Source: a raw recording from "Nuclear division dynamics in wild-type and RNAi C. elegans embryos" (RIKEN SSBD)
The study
A collection of 3D time-lapse DIC recordings of early C. elegans embryos, either wild type or with one gene silenced by RNAi, made to measure nuclear division dynamics.

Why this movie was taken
It is one recording of many, of a single embryo after RNAi of C34C12.8; the collection also holds another C34C12.8 recording and wild-type (N2) ones. It was not chosen for what it shows and may be uneventful. Imaging is label-free DIC, so there is no fluorescent marker and grey levels are optical contrast. The six panels are six focal planes of the same embryo, 3.5 µm apart, in reading order; a nucleus can pass from one panel to the next. Scale is given as 0.158 µm per pixel. There are 170 frames, 40 s apart, from 0 to 112.7 min; time since fertilisation is not recorded and anterior is not marked. Limits: 133 frames are missing and black, leaving about 37 usable, so events can fall in gaps. Frames were shrunk and each divided by its median brightness, so overall brightness changes are not informative.

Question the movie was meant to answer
When, where and how do nuclei divide in an early embryo with C34C12.8 silenced, compared with wild type?

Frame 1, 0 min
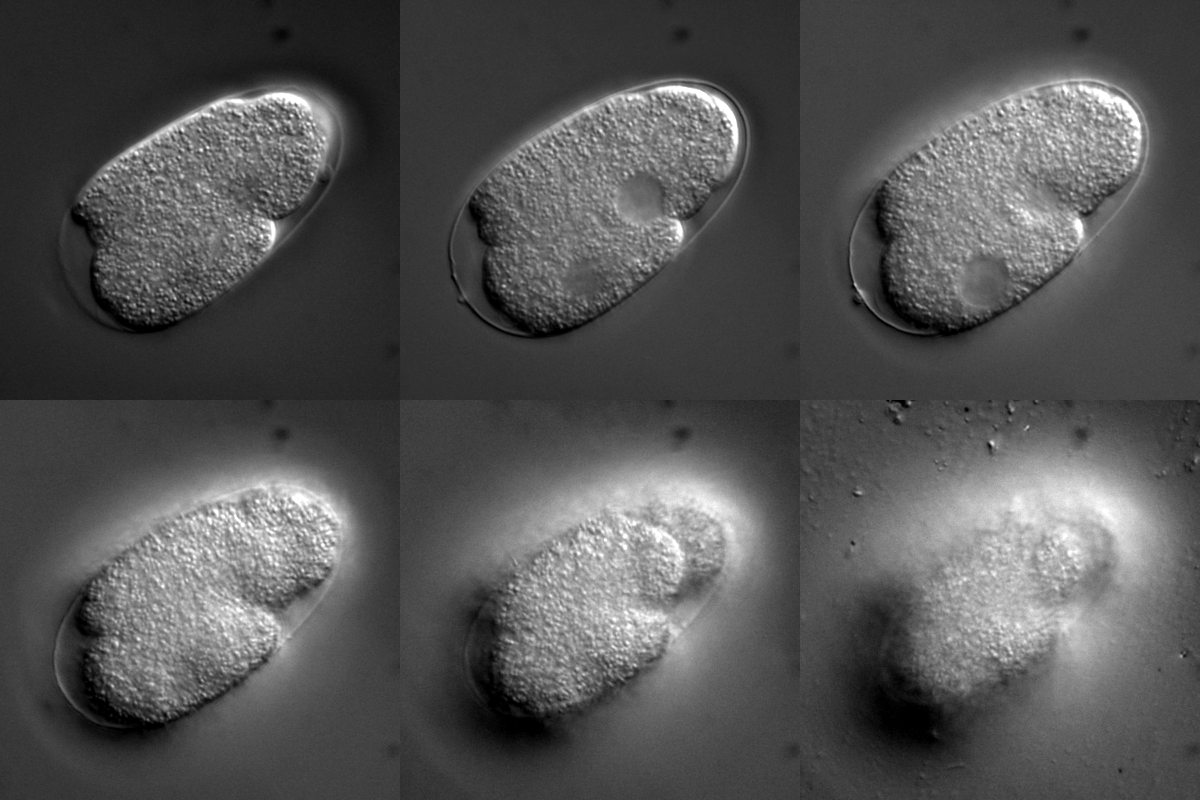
The system is an early *C. elegans* embryo, a large cell packed with yolk granules inside a stiff eggshell. Normally the egg and sperm pronuclei swell while actomyosin contracts the anterior cortex, ruffling it and often forming a temporary pseudocleavage furrow. Microtubules from the sperm centrosomes then bring the pronuclei together, and a spindle pulled toward the posterior divides the zygote into unequal AB and P1 cells, which then divide out of step. C34C12.8 is annotated, as I recall, as a mitochondrial GrpE homologue, a cofactor for the Hsp70 that imports and folds mitochondrial proteins. Its loss might therefore slow division through energy supply, but one embryo cannot establish that.

The embryo is probably still a zygote before pronuclear meeting. Two round, granule-free nuclei, each about 7 to 8 µm wide, lie well apart and one focal plane from each other: one beside the flank indentation, the other toward the gapped end of the shell. Their smooth outlines mean both envelopes are intact, so mitosis has not begun. The cortex is deeply notched on one flank and again near the gapped end, yet no continuous membrane separates the nuclei, which favours pseudocleavage. An incomplete or failed cytokinesis remains possible, especially as the furrow is oblique and another lobe bulges in the deeper planes. Later frames should show whether the nuclei meet.

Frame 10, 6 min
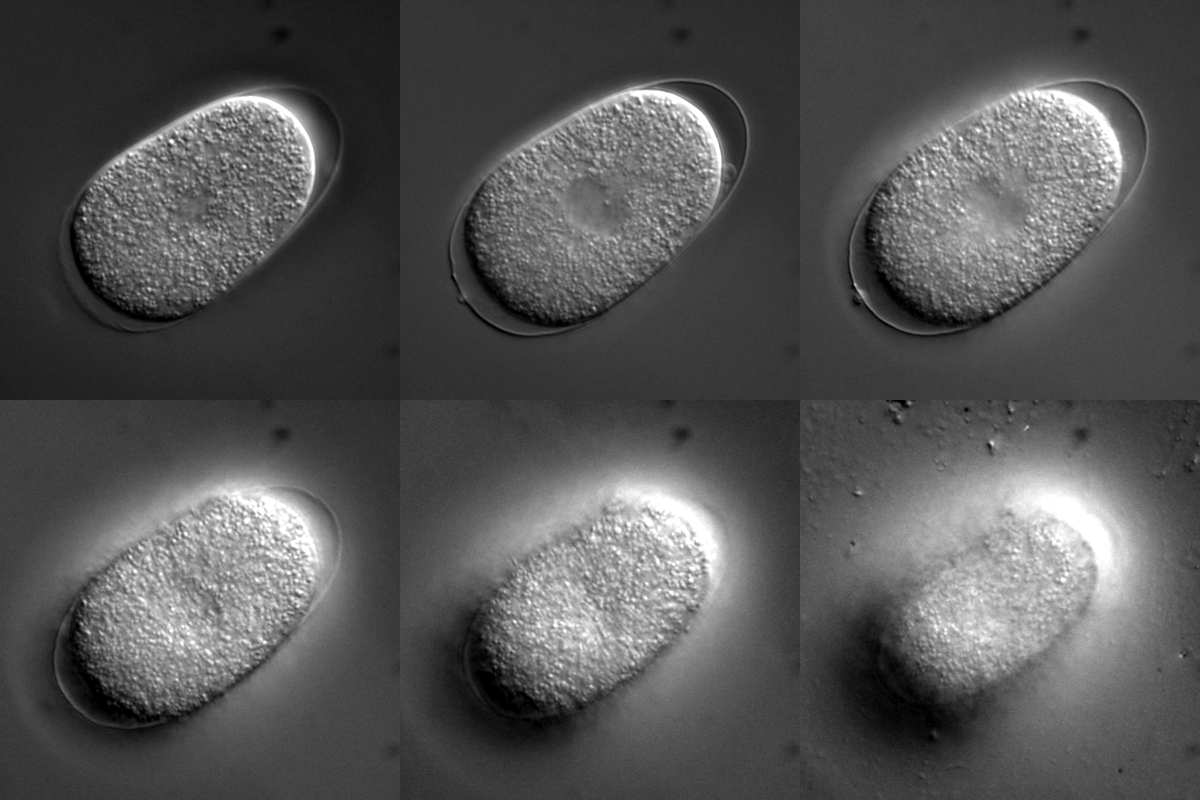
The zygote has come through pronuclear migration and is probably entering its first mitosis. The two separate round pronuclei are gone, and near the cell centre lies one granule-poor area spanning about three focal planes, with a blurred, irregular edge. The pronuclei have presumably met and been centred by dynein pulling on astral microtubules. The loss of crisp outlines suggests that their envelopes are breaking down and a spindle is assembling, but no spindle poles or axis can be made out and the meeting itself was not captured.

The notches and deep lobe have vanished, leaving a smooth, undivided oval. This supports pseudocleavage, as actomyosin contractility relaxes before mitosis, although regression of a failed cytokinesis is not formally excluded. The rounder cell has drawn away from the shell at both ends. A small vesicle in the newly opened gap may be a polar body, which would tentatively mark that end as anterior. So far nothing suggests arrest.

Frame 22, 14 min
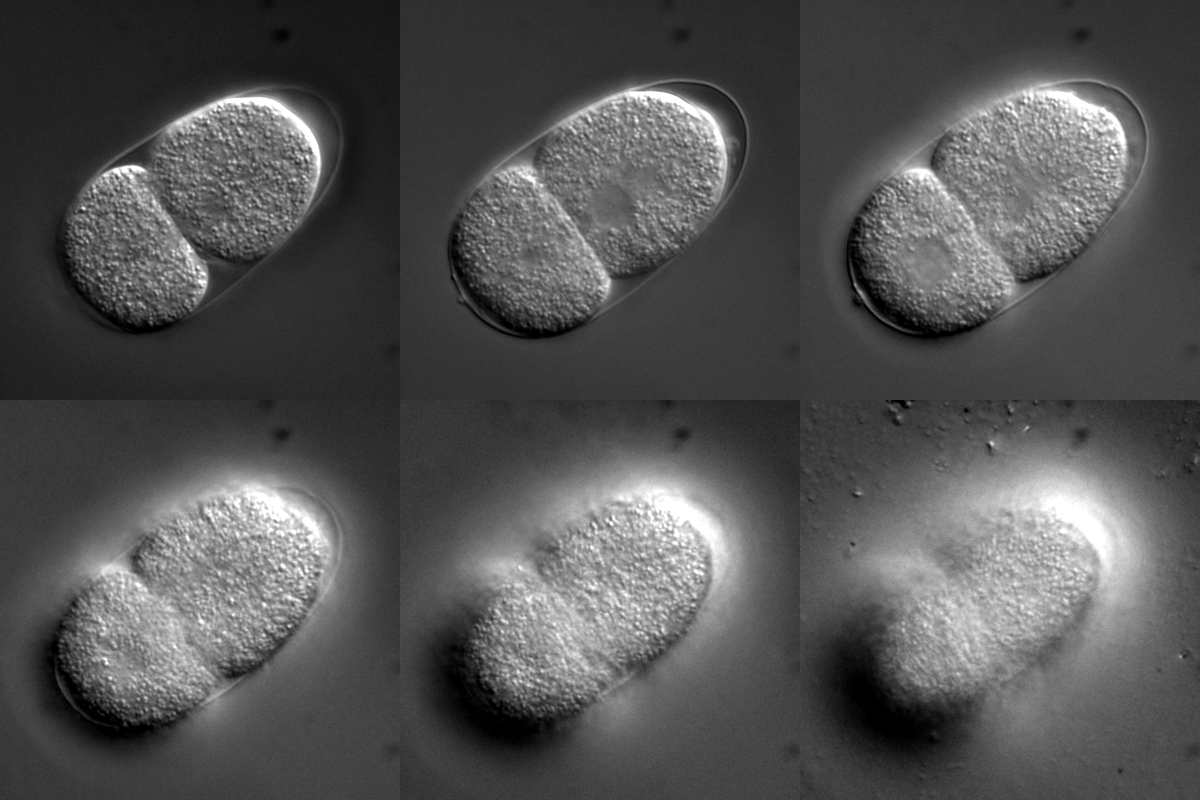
The zygote has completed its first mitosis and cytokinesis, producing two unequal daughters, probably AB and P1. A continuous boundary separates them through the sharper focal planes. The larger cell lies at the end with the possible polar body, supporting that end as anterior. In wild type, PAR polarity makes cortical dynein pull harder on the posterior spindle pole, displacing the furrow that actomyosin then closes. The size difference suggests this mechanism worked here, although the spindle and furrow ingression fell in the gap.

Each daughter has a granule-poor nuclear area: AB's lies off-centre near the new contact, P1's is nearer its cell centre and a focal plane deeper. Nuclei have therefore probably re-formed for interphase, though P1's blurred edge leaves its exact phase uncertain. One nucleus per cell makes an earlier failed cytokinesis less likely. Passing from probable mitotic entry to two cells within 8 minutes shows no obvious delay; the next test is whether AB divides before P1.

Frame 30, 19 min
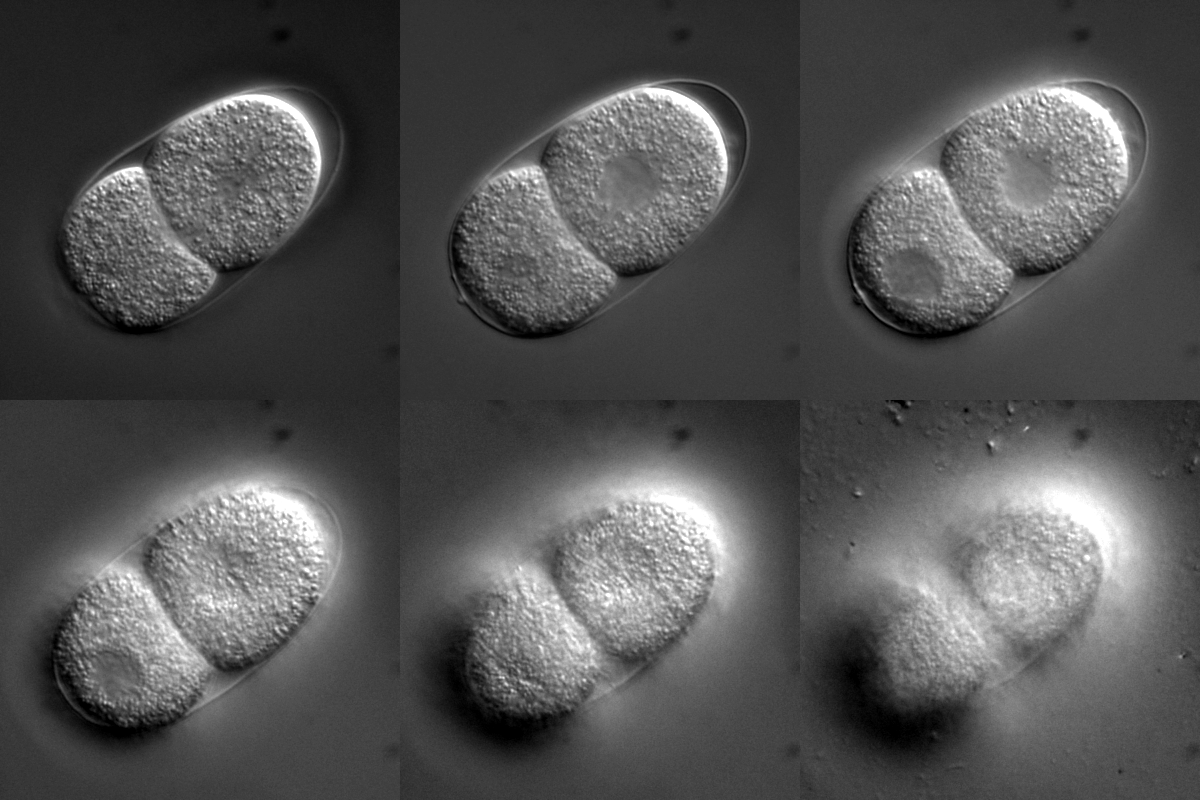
AB is probably in late interphase or prophase, preparing to enter mitosis ahead of P1, the asynchrony expected after an unequal first division. In AB, the nucleus first swelled into a distinct disc and moved from near the contact to the cell centre, probably carried by microtubules and dynein. By 19 min its outline is slightly ragged, but it is still a full, round, granule-free disc, so the envelope has probably not yet broken down and no spindle, poles or chromosomes can be seen.

P1's nucleus also enlarged, as expected while a nucleus imports protein, but it remains round and smooth-edged, now lying farther from the contact. This supports the earlier reading that both nuclei had re-formed. In wild type P1 divides about 2 min after AB, because AB inherits more mitotic activators, such as PLK-1 and cyclin B3, while a replication checkpoint further slows P1 [PMC7859328].

AB has also rounded and now bulges into P1, making the once nearly straight contact curved; this began by 17 min. In wild type the same bulge comes from higher actomyosin tension in AB and is deepest about when AB's envelope breaks down, 8 min into the two-cell stage [PMC3254656]. The bulge therefore fits an AB cell close to mitosis. Nothing yet indicates cell-cycle arrest.

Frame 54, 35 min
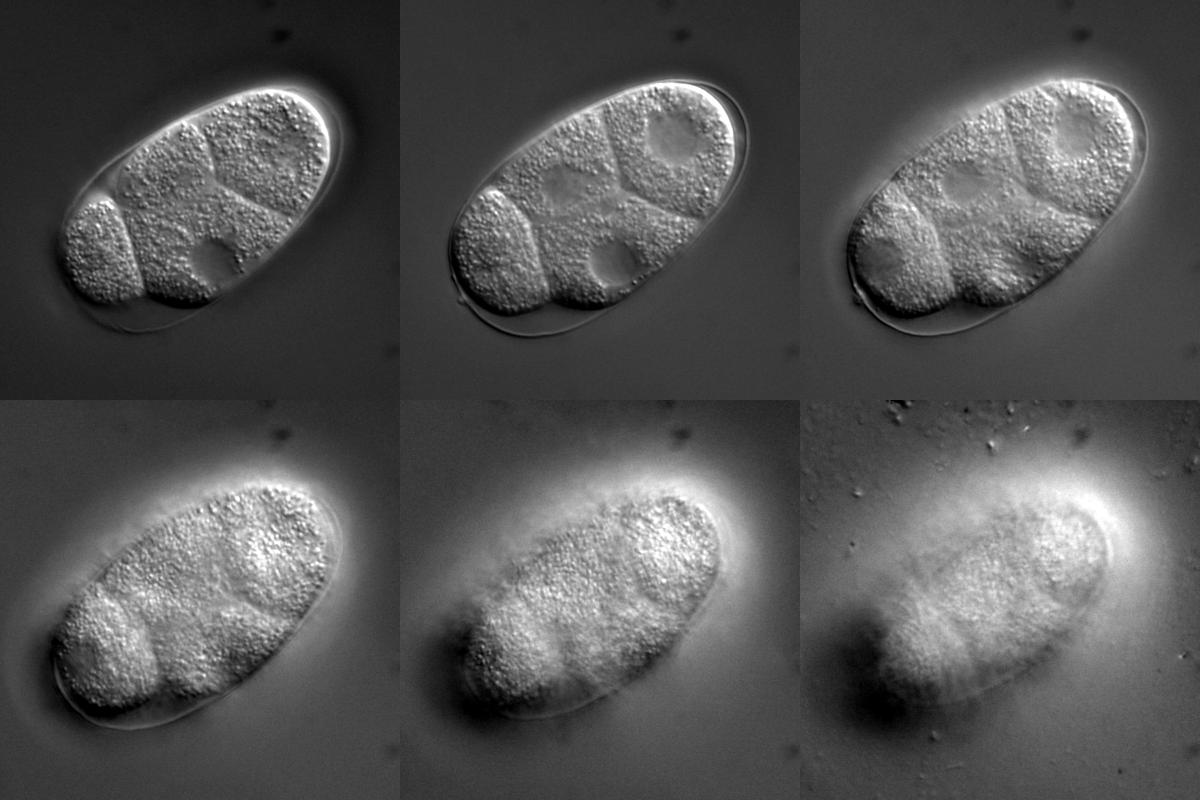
Both AB and P1 have divided, giving a four-cell embryo. Four cells are now separated by membranes, each with one granule-poor nucleus, so chromosome segregation and cytokinesis worked well enough to give each daughter a single nucleus. Both divisions fell in the gap, so their order was not seen directly.

The cells form the diamond expected when AB's spindle lies transversely and P1's lies along the long axis, and the shell forces AB's daughters to skew. ABa occupies the presumed anterior end, the smaller P2 the opposite end, and ABp and EMS lie side by side between them. P2's small size suggests that P1 also divided unequally.

ABa and one middle cell have large nuclei, the middle one round and sharp, whereas the other middle cell's nucleus is smaller and irregular. Nuclei grow and round up as they re-form, so the advanced pair are probably the AB daughters, ABa and ABp, and the irregular nucleus belongs to EMS, born slightly later from P1. P2's rounded shape beside a deep cleft likewise suggests that P1's cytokinesis was recent. This indirectly supports AB having divided first. Sixteen minutes from AB's late interphase to this stage suggests no gross delay.

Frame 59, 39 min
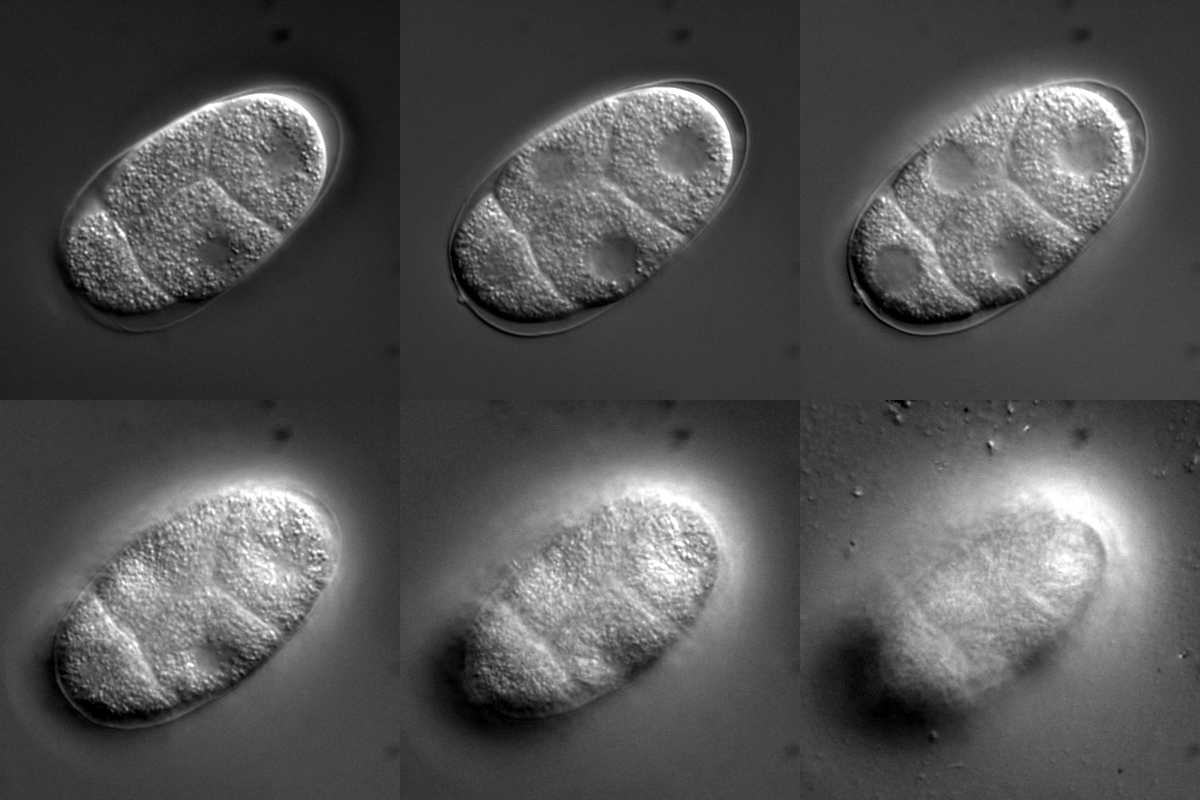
The four cells are still in interphase, settling against one another while their nuclei round up and probably prepare for the next division. P2, which bulged as a rounded cell beside a deep cleft at 35 min, has spread along both middle cells, and the cleft is nearly gone by 37 min. This is probably post-cytokinetic relaxation of cortical tension, with adhesion enlarging the contact. In wild type, P2 signals through such contacts to ABp (Notch) and EMS (Wnt), but signalling cannot be seen here.

All four cells now show a rounded nuclear area, and those of the middle cells lie slightly deeper, probably moved by microtubules. The formerly irregular middle nucleus has become a round, smooth disc, as expected of a nucleus that had only recently re-formed. This supports its belonging to EMS, with the nucleus that was already sharp belonging to ABp.

ABa has rounded, its border curving more and the shell gap at its end widening. This could be early mitotic rounding, but its nucleus remains a distinct disc, with no spindle visible.

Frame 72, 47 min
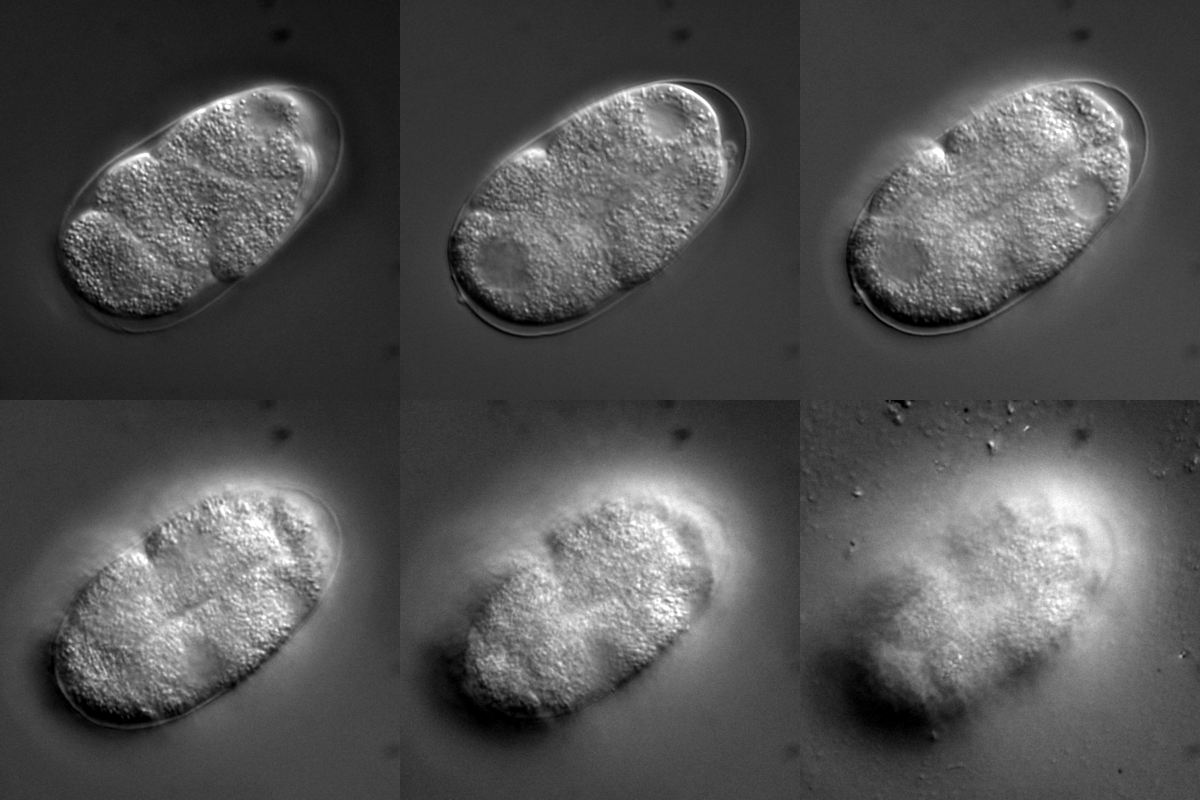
ABa, probably with ABp, has gone through mitosis, EMS is now being cleaved, and P2 remains in interphase. ABa's single large nucleus has been replaced by two smaller, well-separated nuclei at the anterior end, about a focal plane apart. Their clear outlines suggest that envelopes have already re-formed around the segregated chromosomes. The old oblique contact behind ABa is gone. This supports reading ABa's rounding at 39 min as early mitotic rounding, although the spindle and furrow fell in the gap.

EMS is being partitioned across the embryo's long axis. A deep notch cuts its free surface through all the sharper planes, leaving a cell next to P2, presumably E, and a larger one toward the anterior, presumably MS, with a faint granule-poor area. A membrane running along the embryo's length separates them from the ABp side. So sharp and deep an indentation at the middle of one cell is best explained by a cytokinetic furrow.

ABp is harder to follow: its old nucleus has gone, and a smaller one lies deep on the side opposite EMS, probably in one of its daughters. P2 keeps one large, round, smooth-edged nucleus, so the germline lineage is last. This order, AB daughters, then EMS, then P2, matches wild type.

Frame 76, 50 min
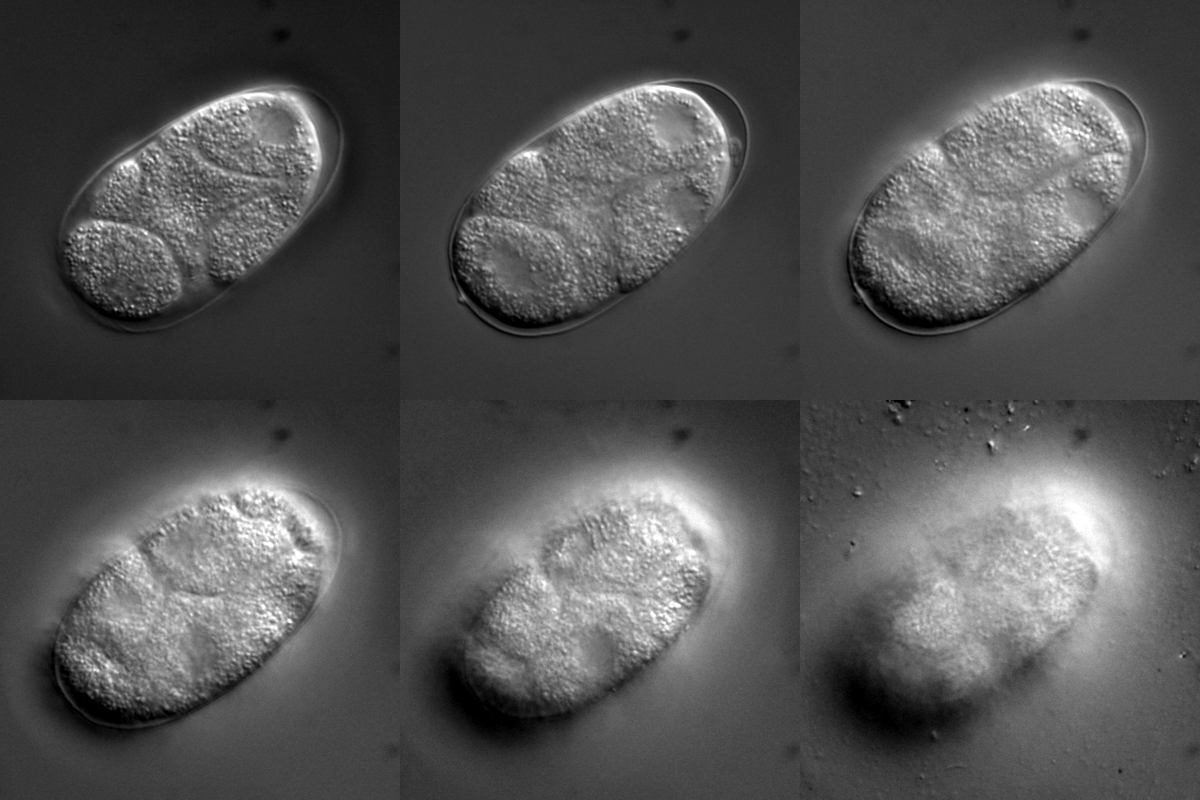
P2 is now in mitosis, the last of the four-cell-stage lineages to divide. Its large, round, smooth-edged nucleus has become an elongated granule-poor area with a blurred outline, which is probably the spindle region after envelope breakdown, although poles and chromosomes are not resolved. P2 has also rounded up, bulging into its neighbours along a strongly curved border, as expected when actomyosin raises cortical tension in mitosis. In wild type, P2 likewise lags the AB cells and EMS, so the order still looks normal.

EMS has finished dividing: the notch seen at 47 min now continues inward as a membrane, with one granule-poor nuclear area on each side, presumably E's beside P2 and MS's anterior to it. A sharp boundary separates MS from a deep cell with its own granule-poor area, probably one ABp daughter. A wedge of cytoplasm near the surface, between P2 and ABa's daughters, is probably the other, its nucleus out of view.

ABa's daughters have meanwhile settled into separate interphase cells: a clear membrane now runs between their two nuclei, and the anterior outline has smoothed as contractility relaxes and contacts spread.

